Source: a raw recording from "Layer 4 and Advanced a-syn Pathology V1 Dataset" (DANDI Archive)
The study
Alpha-synuclein preformed fibrils, which seed Lewy-like aggregates, were injected into mouse primary visual cortex (V1), and neuronal calcium was imaged there in vivo, in layer 4 at 3-6 months and in another mouse line at an advanced stage of pathology.

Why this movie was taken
It is one of many runs made to follow V1 activity over months. This is a spontaneous activity run 3 months after injection in a live Scnn1a-Cre:GCaMP8s mouse; whether it received fibrils or was a control is not stated. Two-photon imaging of GCaMP8s, mainly in layer 4 excitatory neurons; it brightens when they fire and does not label aggregates. Left: fluorescence, fixed contrast. Right: rise above baseline (dF/F against each pixel's 30th percentile in the clip), black 0% to white +68%; fine speckle is noise, embossed edges are tissue motion. The clip covers 0 to 59.6 s in 150 frames, from raw frames 1801-2400 of 3000 at 10 Hz, 4 averaged per frame (0.4 s), so fast events are blurred. Frames were rigidly aligned and smoothed; bleaching was not corrected. Scale not recorded; the view may be rotated or mirrored. The excerpt was not chosen for its content.

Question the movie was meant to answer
Which cells, if any, change in brightness without a designated visual stimulus, when, how often, and separately or together?

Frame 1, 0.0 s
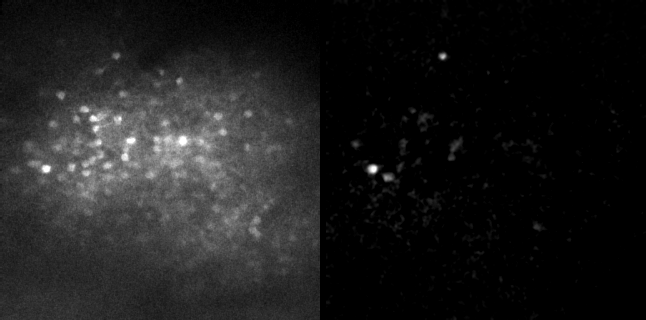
These are mainly layer 4 excitatory neurons in the visual cortex of a live mouse, the main cortical targets of visual input from the thalamus, which they pass on to other layers while also exciting one another. When such a neuron spikes, voltage-gated channels admit calcium, GCaMP8s binds it and brightens, and the signal fades as calcium is cleared. Without a designated stimulus, firing reflects ongoing thalamic and cortical drive and behavioural state. Alpha-synuclein is normally a presynaptic protein, so seeded aggregates could plausibly disturb this traffic, but this animal's treatment is not stated and aggregates are unlabelled. The run asks which cells fire spontaneously, and whether alone or together.

At this moment activity is sparse. Dozens of somata stand out from a haze that is probably neuropil and out-of-focus cells, yet only a few are clearly above baseline: one strongly elevated neuron at the flank of the labelled patch, a weaker spot beside it, and an isolated cell at the patch's edge. The brightest soma near the patch centre shows little rise, so its brightness probably reflects high expression or resting calcium. In the close-up, faint elongated and patchy signals may be weakly active cells or neuropil. One frame cannot show whether these signals are rising or decaying, or whether the cells are coordinated.

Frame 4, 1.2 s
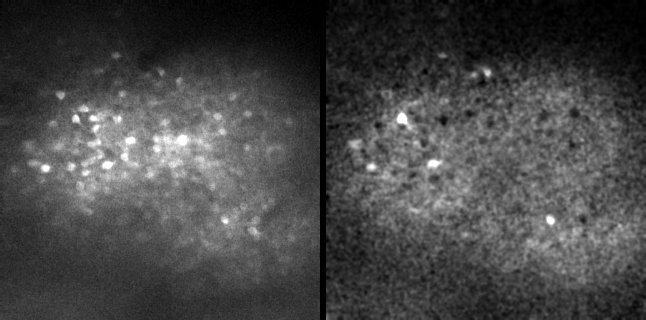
The network moves from sparse activity to a broad rise that is probably mostly a shared burst of input. The isolated edge neuron and the strongly elevated flank neuron fade from the start, so both were probably clearing calcium after earlier spikes. A neuron in the sparser, far part of the patch rises by 0.8 s; by 1.2 s it is brighter, and two neurons in the dense cluster and one at the top edge have joined it, while the haze reaches about a third above its quiet level. GCaMP8s in axons and dendrites would brighten this way if many cells became active together. Arousal or movement could drive it, but in other mice most V1 excitatory cells respond little to running in darkness (PMC5030095), and neither lighting nor behaviour is recorded here.

Tissue motion is a weaker alternative. The somata that look dark in the dF/F have not dimmed: they gain nearly as much light as the tissue around them, which is a smaller fraction of an already bright cell, as expected of quiet somata amid active neuropil. The sparsely labelled surroundings rise too, perhaps from scattered or out-of-focus light. Recruitment looks staggered, but synchrony remains unproven.

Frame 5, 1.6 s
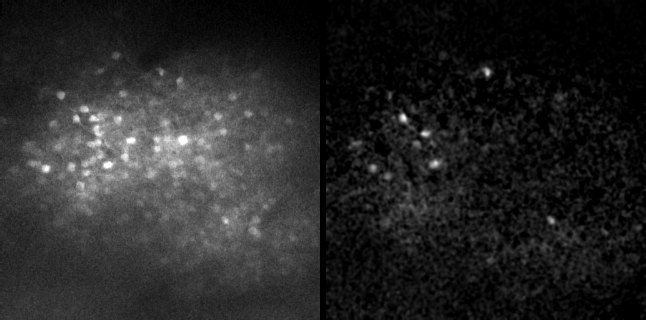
The broad rise loses about three quarters of its height within 0.4 s while a handful of neurons stay elevated, a speed that calcium clearance alone can explain. In layer 2/3 neurons of mouse V1, GCaMP8s fluorescence halved in a median of about 0.14 s after visual stimulation (PMC10060165), so shared activity in axons and dendrites could end this quickly once firing stops. The somata that had looked dark in the dF/F blend back in mainly because the light around them is gone. Faint glow beneath the dense cluster and in the far part of the patch is probably residual neuropil activity.

The surviving signals are better evidence of firing by single cells. The far neuron and the two cluster neurons are still above baseline, probably clearing calcium after spikes. Between those two, another cluster neuron that had not exceeded its surroundings at 1.2 s is now clearly elevated, suggesting later firing, and the top-edge neuron is still bright. The flank neuron also remains active. Several neurons are thus elevated together, but with different timing, which does not establish a common drive.

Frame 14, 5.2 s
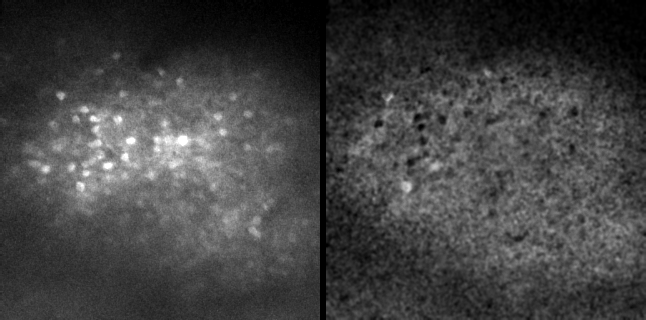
The layer 4 network passes through a quiet spell and then into a second, longer broad rise. After a small rebound at 2.0 s the haze is near baseline from 2.4 to 3.2 s and most earlier responders fade, including the far neuron, consistent with calcium clearance after a short bout of spikes. The cluster neuron nearest the dense group's lower side stays elevated until the haze returns, suggesting sustained or repeated firing, and a neuron below the cluster flickers on at about 3.2 s, in the quiet.

The haze creeps back from 3.6 s, holds steady from 4.0 to 4.8 s and then jumps to nearly a third above its quiet level at 5.2 s. Its persistence, and its greater strength over the labelled patch, make shared neuropil activity the likeliest source. Several cluster somata look dark in the dF/F, but they still gain light in absolute terms, so they are mostly quiet cells amid brighter neuropil; a slight shift of the tissue may deepen the contrast. Movement or arousal could drive the rise, but behaviour is not shown. One neuron below the cluster brightens from 4.8 to 5.2 s beyond the haze around it, the best candidate for new firing.

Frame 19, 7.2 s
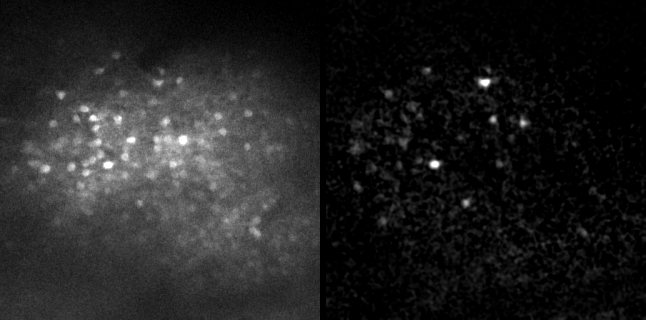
The broad rise now carries a staggered burst of layer 4 firing and then ends, leaving a small set of neurons loaded with calcium. One neuron at the patch's edge brightens by 5.6 s. By 6.0 s, others below the dense cluster and in the far part join it. By 6.4 s, a top-edge neuron and a cluster neuron are strongly elevated, and two neurons between them stand out by 6.8 s. The candidate below the cluster at 5.2 s had already faded, so its bout was brief or partly refocusing.

The haze peaks at 6.4 s, concentrated over the labelled patch, just as most dark somata recover. This favours shared neuropil activity over defocus alone, although the surroundings also rise and fall. By 7.2 s the haze is gone; the top-edge and cluster neurons remain bright while others dim, so their firing was probably stronger or more prolonged. The spread of onsets suggests common excitability, perhaps arousal, rather than strict synchrony.

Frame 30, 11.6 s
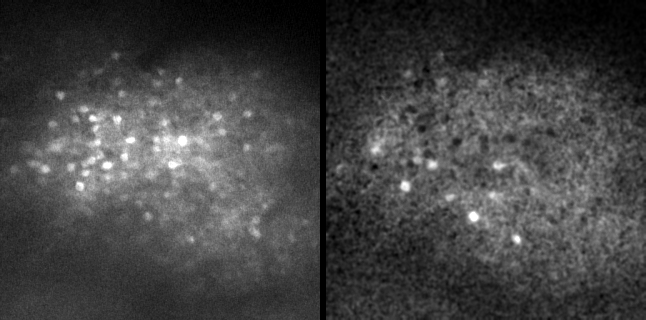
The layer 4 network falls quiet, then enters a third broad rise with a largely different set of strongly active neurons. From 7.2 to 8.8 s the top-edge neuron and its neighbours fade as calcium is cleared. The bright cluster neuron also dims, but it rebrightens at 9.6 s while the haze is still at or below baseline. That fits renewed spiking and shows that one cell can fire without a population-wide rise.

The haze flashes up for a single frame at 10.0 s, is gone at 10.4 s, then builds from 10.8 s to about 30% above its quiet level at 11.6 s. One neuron below the cluster and another at its lower flank begin to rise by 10.8 s and a third, farther below, by 11.2 s; all brighten sharply by 11.6 s, when one near the patch centre joins them. A faint curved signal beside the central neuron may be an active process.

These compact signals exceed the haze and probably report spikes. The haze is stronger over the labelled patch, and almost every soma, including those dark in the dF/F, gains light with it, so shared neuropil activity explains it better than tissue motion.

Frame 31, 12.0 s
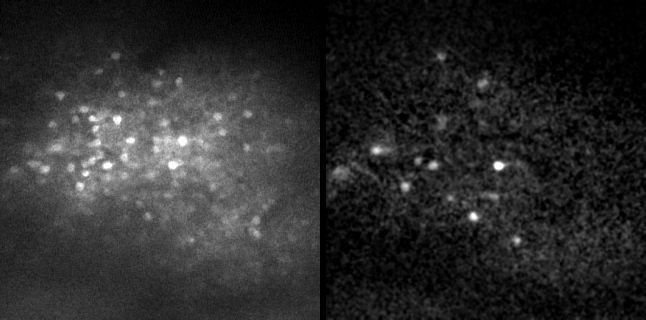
The third broad rise subsides quickly, leaving a separate group of layer 4 neurons with raised calcium. The central neuron brightens further as the haze falls, so it probably kept firing or fired again, though refocusing may add a little because its soma looked like a crescent at 11.6 s and is now compact. A short process still joins it, supporting a dendrite or axon as the source of part of the curved signal.

The two neurons below it remain elevated, the farther one already dimmer, consistent with calcium clearance after a bout. Several neurons in and beside the dense cluster also remain active, and one near the top edge stands out more clearly, perhaps only because the haze has fallen.

The haze loses about half its height within 0.4 s. That is no faster than GCaMP8s allows, since it can halve in under 0.25 s in V1 neurons (PMC10060165), so a shared pause in firing explains the fall without motion. The remaining haze, clearest in the far lower patch, is probably neuropil activity still decaying. The surviving somata have different time courses, so they overlap without firing in lockstep.

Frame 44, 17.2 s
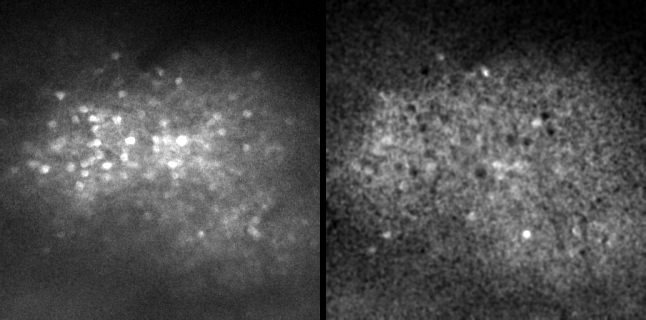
The layer 4 network winds down, then enters a fourth broad rise with another change of active neurons. The central neuron reaches its maximum by 12.4 s, when the haze has gone, stays high until about 13.6 s and has mostly faded by 14.8 s. GCaMP8s halved in a median of about 0.14 s after visual stimulation in V1 (PMC10060165), so this plateau suggests more than a second of continued spiking, tapering at the end. One neuron below it partly rebrightens at 13.6 and 14.4 s, perhaps with a few more spikes. The quiet is broken by a faint diffuse rise at 13.6 s and a clearer one at 15.2 s, when a top-edge neuron and a lower-patch spot also appear briefly.

The haze builds again from 16.0 s, reaching about a third above its quiet level by 17.2 s, mostly over the labelled patch, as shared neuropil input would. A neuron in the lower patch rises with it, peaks at 16.8 s and is still the strongest signal; it neighbours the earlier lower responder but is a different cell, making new firing likely. Two small spots beyond the patch's lower edge may be somata joining or coming into focus. A bright-dark pair on the far side suggests slight local displacement, so "recruitment" there is uncertain.

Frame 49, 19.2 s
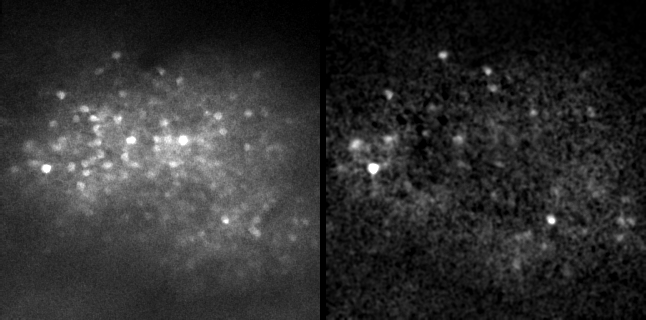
The fourth broad rise plays out as a relay of overlapping bouts and the widest recruitment so far, then gives way to firing in just a few layer 4 neurons. The haze stays about 40% above its quiet level from 17.6 to 18.4 s, mostly over the labelled patch, which fits shared neuropil input. Within it, the lower-patch neuron is already declining and has largely faded by 18.4 s, adjacent cells at the cluster's flank brighten at 17.6 s, and a neuron at the cluster's lower side stands out at 18.4 s. Top-edge neurons, up since about 17 s, brighten further by 18.8 s, when nearly twenty compact sites exceed their surroundings at once.

As the haze falls, two earlier participants fire again: the flank neuron that was bright at 0.0 s and the lower, far neuron that was bright at 1.2 s both brighten from 18.8 to 19.2 s. Their opposite course favours late spiking over neuropil contamination. Cluster somata still look dark at 19.2 s, but some haze remains, and bright quiet cells stand out this way without moving. The two spots beyond the patch's lower edge soon faded, leaving their recruitment unsupported.

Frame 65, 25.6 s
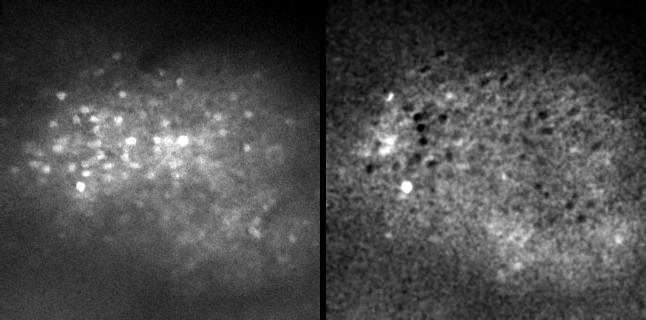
The layer 4 network goes more than five seconds without a strong broad rise, then enters its fifth. The flank neuron holds near its maximum from 19.2 to about 20.4 s and then declines until it is barely above baseline at 22.4 s. GCaMP8s decays much faster than this, so it probably spiked through the plateau and tapered off, whereas the late lower-patch neuron is nearly gone by 20.4 s, as after a short bout. A neuron beside the brightest central soma is briefly elevated at 20.4 s, and another in the lower patch at 22.4 s, each during only weak haze. These weak rises recur at 20.4, 22.0 and 23.6 s, so the interval is subdued rather than silent; the embossed edges at 22.0 s show a small shift of the tissue.

By 25.6 s the haze is about a third above its quiet level, strongest along the lower patch and the cluster's flank, and one neuron at the cluster's lower edge far exceeds it. That neuron was faint at 24.4 s and already very bright at 25.2 s, so it probably fired a new, strong burst. Nearly all somata, including most that look dark in the dF/F, gain light, so shared neuropil activity is the likelier cause, with slight displacement in the cluster.

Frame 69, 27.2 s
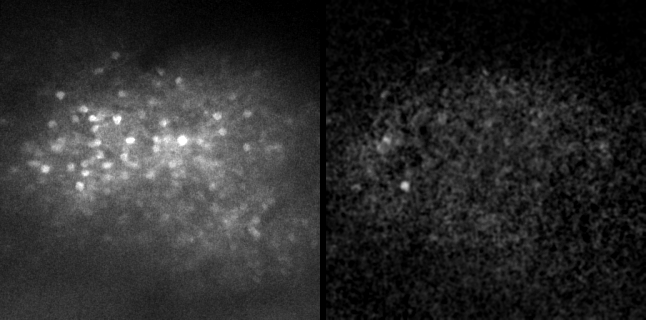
The fifth broad rise winds down over about 2 s, with few layer 4 neurons strongly active. The haze over the labelled patch stays about 30% above its quiet level through 26.4 s, eases at 26.8 s and is still above baseline, at less than half its peak, at 27.2 s. Most somata that look dark in the dF/F at 25.6 s do so less by 26.4 s while the haze is nearly unchanged. Because the haze outlasts that slight displacement, shared activity in axons and dendrites is its likeliest source.

The strong neuron at the cluster's lower edge stays high to 26.4 s and dims by 26.8 s but is still elevated at 27.2 s, so its burst was sustained and probably tapering, perhaps with some late spikes. An outer-flank neuron is elevated at 26.0 s and gone by 26.8 s, while its neighbour nearer the cluster persists to 27.2 s. Diffuse patches in the lower patch disappear by 26.8 s, and could be neuropil or out-of-focus cells. Weak spots in the cluster and on the far side at 26.8 s do not persist, so they are not secure evidence of new firing.

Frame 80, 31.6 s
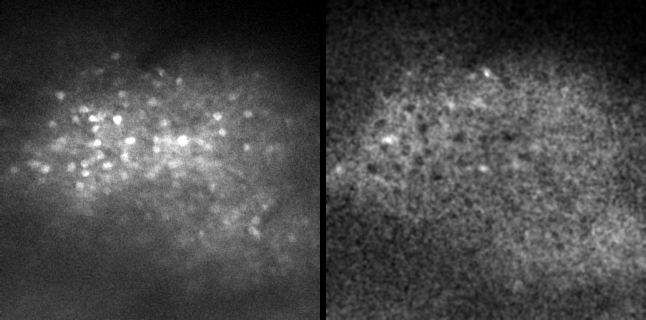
After a quiet pause, the layer 4 network enters a sixth broad rise, and a few neurons become active ahead of its peak. From 28.0 to 29.6 s the haze sits near or below baseline, and the strong neuron at the cluster's lower edge fades to almost nothing, consistent with calcium clearance once its late spiking ended.

At 30.0 s haze returns mainly in the upper patch, and two compact cells, one between the cluster and the top edge and one at the patch's outer edge, already exceed it and stay elevated at 30.8 s, so they probably fired early. A top-edge neuron and one below the brightest central soma are faint at 30.8 s; the latter is clear by 31.2 s and both by 31.6 s, when a flank neuron has brightened too. By then haze covers even the lower patch, about a third above its quiet level.

This build-up over about 1.6 s suggests spreading shared input. Tilting tissue could mimic the sequence, but no soma dims at the peak: even those that look dark in the dF/F gain light with the tissue around them, as quiet cells amid active neuropil would.

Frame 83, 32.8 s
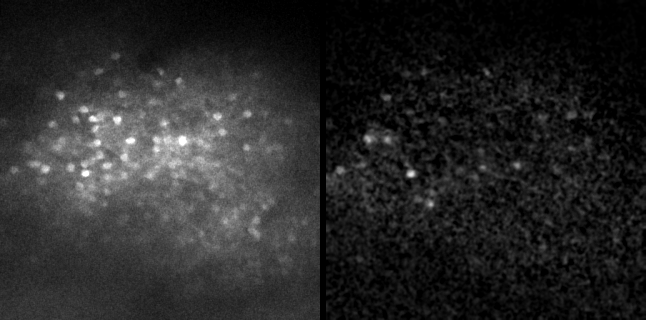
The sixth broad rise breaks off in two steps, and layer 4 firing passes from its early participants to late ones at the dense cluster's lower side. The haze falls at 32.0 s, rebounds at 32.4 s and drops to about a third of its peak by 32.8 s. The embossed edges at the rebound show some displacement, but no soma dims even where the dF/F looks dark, so a second pulse of shared neuropil activity is the likelier source of the added light.

The neuron below the brightest central soma peaks at 32.0 s and then dims, while its neighbour, faint at first, stands out at 32.4 s and outlasts it. The top-edge neuron fades, consistent with calcium clearance after a bout. At the flank, a second cell joins the first by 32.0 s, and both remain elevated.

A cluster neuron with little signal at 32.0 s is very bright at 32.4 s and stays so after the haze falls, as does a weaker cell just below it. Their persistence makes late spiking more likely than defocus, and the staggered onsets again argue against lockstep firing.

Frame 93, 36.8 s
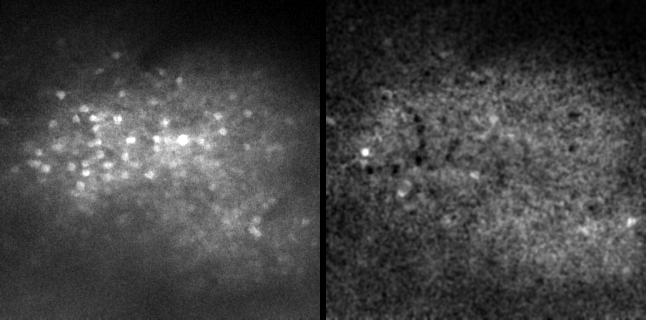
The layer 4 network falls quiet, apart from one brief haze, and then enters a seventh sustained broad rise, with at least one neuron active before it. The late cluster neuron is dimmer but still elevated at 33.6 s and almost gone by 34.8 s, consistent with spiking that tapered off and calcium being cleared. The haze at 34.0 s appears and vanishes within about a second. Somata lose some contrast against it, a sign of slight displacement, but none actually dims, so it is probably a short shared neuropil event with a little motion; a top-edge neuron and a cluster neuron that stand out only then could have fired or merely entered focus.

A neuron at the cluster's lower side is faint at 34.4 s, clear by 35.2 s while the haze is at baseline, and brightest at 36.0 s as the haze returns, making early spiking likely. By 36.8 s it has faded to a ring-like outline, while an outer-flank neuron has become the strongest signal and a far-edge cell has joined. The haze, now nearly 30% above its quiet level and strongest over the lower patch, is probably shared neuropil activity, while the ring suggests that small displacement persists.

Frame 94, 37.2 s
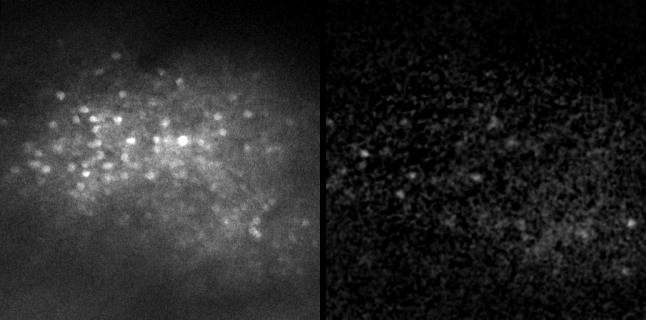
The seventh broad rise loses about two thirds of its height within 0.4 s, leaving a handful of layer 4 neurons with modestly raised calcium. GCaMP8s in V1 neurons can fall this fast (PMC10060165), and the somata had not actually dimmed beneath the haze, so the drop is probably shared activity ending rather than tissue returning to focus. A faint glow persists over the lower patch, where the haze was strongest, as slowly clearing axons and dendrites would leave.

The outer-flank neuron dims sharply but stays elevated, as do the far-edge cell and the neuron below the brightest central soma. All three were already active within the haze, so they are probably clearing calcium after spikes; the far-edge cell stands out more from its surroundings than before, so it may have fired a little longer. The ring at the cluster's lower side is now a weak compact spot, suggesting that displacement helped shape the ring and that its fading was not purely calcium clearance. A faint cluster cell just above it could have fired late or simply been unmasked.

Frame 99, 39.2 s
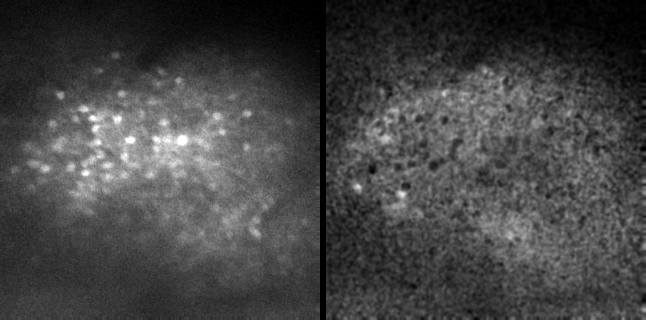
The layer 4 network pauses for only about a second before an eighth broad rise begins. At 37.6 and 38.0 s the haze is near or below baseline, and the outer-flank, far-edge and central responders fade to faint traces, consistent with calcium clearance after their bouts.

Faint haze returns at 38.4 s, strengthens sharply by 38.8 s and is slightly stronger at 39.2 s, nearly 30% above its quiet level. It favours the labelled patch, as shared neuropil input would. Many somata look dark in the dF/F, but none dims: they gain as much light as their surroundings, which is a small fraction of a bright cell, so most are probably quiet rather than displaced. A broad glow in the lower patch at 39.2 s exceeds the nearby haze and could be local axons and dendrites or out-of-focus cells.

Two compact signals stand out at 39.2 s. The one at the outer flank is the better candidate for new firing, with no dark partner touching it; the one at the cluster's lower side, at the neuron active at 36.0 s, lies against a dark soma, so tissue shift may create part of its gain. Neither has yet outlasted the haze, so spiking remains provisional.

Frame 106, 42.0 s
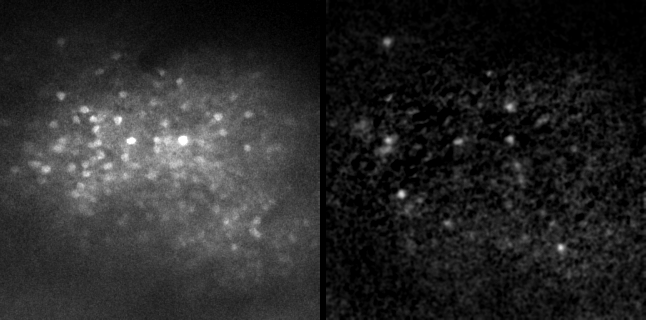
The eighth broad rise eases by 40.0 s, then surges to the strongest haze so far with many layer 4 neurons active together. The tissue does move here: somata dim slightly at 40.0 s and visibly blur at 40.4 s, the least sharp moment so far. By 40.8 s they are nearly as sharp as usual, yet the haze peaks at more than 40% above its quiet level, much weaker outside the labelled patch, and about a dozen compact signals stand out. A strong pulse of shared input, perhaps linked to movement or arousal, fits this better than defocus. In number of cells it rivals but does not exceed the event near 18.8 s.

The haze fades by 42.0 s, while several of these neurons stay elevated and dim at different rates. The far-side cell fades quickly, but the cell at the cluster's lower side and one in the lower patch remain bright, suggesting longer spiking. The former was weak at 39.6 s, so its earlier signal was brief or partly displacement. The brightest central soma, usually flat or dark, is strongly elevated from 40.8 to 41.6 s, suggesting it can fire as well as being intrinsically bright.

An isolated cell beyond the cluster appears by 41.6 s, and a neuron above the brightest soma by 42.0 s; both are candidates for late firing.

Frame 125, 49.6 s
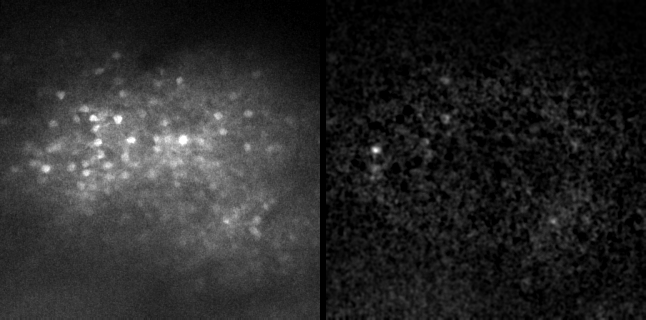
The layer 4 network falls unusually quiet after its strong joint event, then resumes with two brief diffuse rises and scattered firing. By 43.2 s only faint traces remain in several responders, including the isolated cell, the brightest central soma, the cluster's lower-side cell and the lower-patch cell. The neuron above the brightest soma is already gone, so its late bout was probably short. By 44.4 s nearly all have faded and the diffuse signal is at its lowest so far, consistent with calcium clearance and weak shared input; a small change of focus may deepen it, since somata are slightly less sharp.

The haze then rises by about 20% from 46.0 to 46.8 s and again at 48.8 s. Somata gain light with it, so it is probably shared neuropil activity, but embossed edges show small shifts and few compact cells join, so a broad rise need not carry strong somatic firing.

A flank neuron rises slightly at 47.2 s, fades by 48.4 s and is the strongest signal at 49.6 s, suggesting two separate bouts without a strong broad rise. A cluster neuron is bright at 48.4 s and weaker by 49.6 s. A small lower-patch spot at 49.6 s lies at the neuron that fired at 1.2 and 19.2 s, but one frame leaves it provisional.

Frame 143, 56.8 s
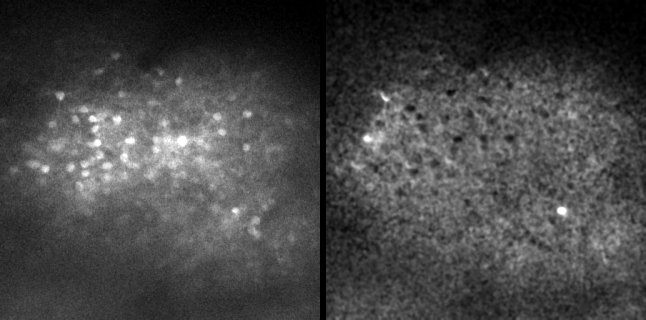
The layer 4 network moves from scattered firing and modest haze into another strong broad rise, and one lower-patch neuron becomes active before it. The flank neuron fades by 51.2 s as a cluster neuron rises. This neuron stays elevated through 52.0 and 53.2 s, is brightest at about 54.0 to 54.4 s, dips by 55.2 s and partly recovers by 56.0 s, so it probably fired repeatedly rather than clearing calcium from one brief burst. Neighbours stand out by 51.6 to 52.0 s, during haze about 20% above its quiet level that favours the far side, but they are dimmer soon after, so their bouts overlap without lockstep. A neuron at the upper edge flashes at 56.0 s, when the haze is almost absent.

The lower-patch neuron is faint at 54.4 s and clear from 54.8 s, dips at 56.0 s and is strongest at 56.8 s, which suggests two bouts rather than one steady build-up. It is a neighbour of the cell behind the spot at 49.6 s, which faded by about 50.4 s. Haze now covers the patch, a third above its quiet level, and nearly all somata gain light with it, favouring shared neuropil activity; the edge neuron's crescent shows that some local displacement accompanies it. A bright flank soma may be firing, but remains provisional.

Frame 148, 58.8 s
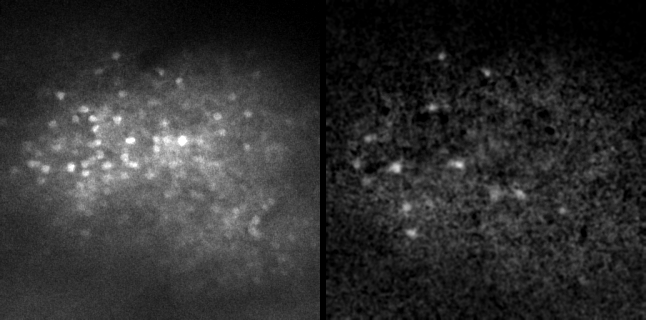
The broad rise hands over from the lower-patch neuron to a staggered set of layer 4 neurons, then fades over about 1.6 s. As the haze peaks at 57.2 s, a neuron at the cluster's outer, lower side fires strongly. By 57.6 s another at the cluster's lower side and a top-edge neuron have joined it, and an upper-cluster neuron stands out at 58.4 s; about ten compact sites are elevated together. The lower-patch neuron is lower from 57.6 s and fades by 58.8 s, so its spiking probably tapered off.

All of these are dimmer but still elevated at 58.8 s, overlapping without lockstep. Almost no soma actually dims as the haze peaks; those that look dark in the dF/F gain light too, so they are mostly quiet cells, and the haze is probably shared activity in axons and dendrites. The flank soma dims, rebrightens at 58.0 s and fades again, so it may have fired twice or moved through focus. The edge neuron's crescent becomes a ring and disappears, as slight displacement would produce. Small spots below the cluster and central soma could be late, weak firing or cells unmasked by the falling haze.

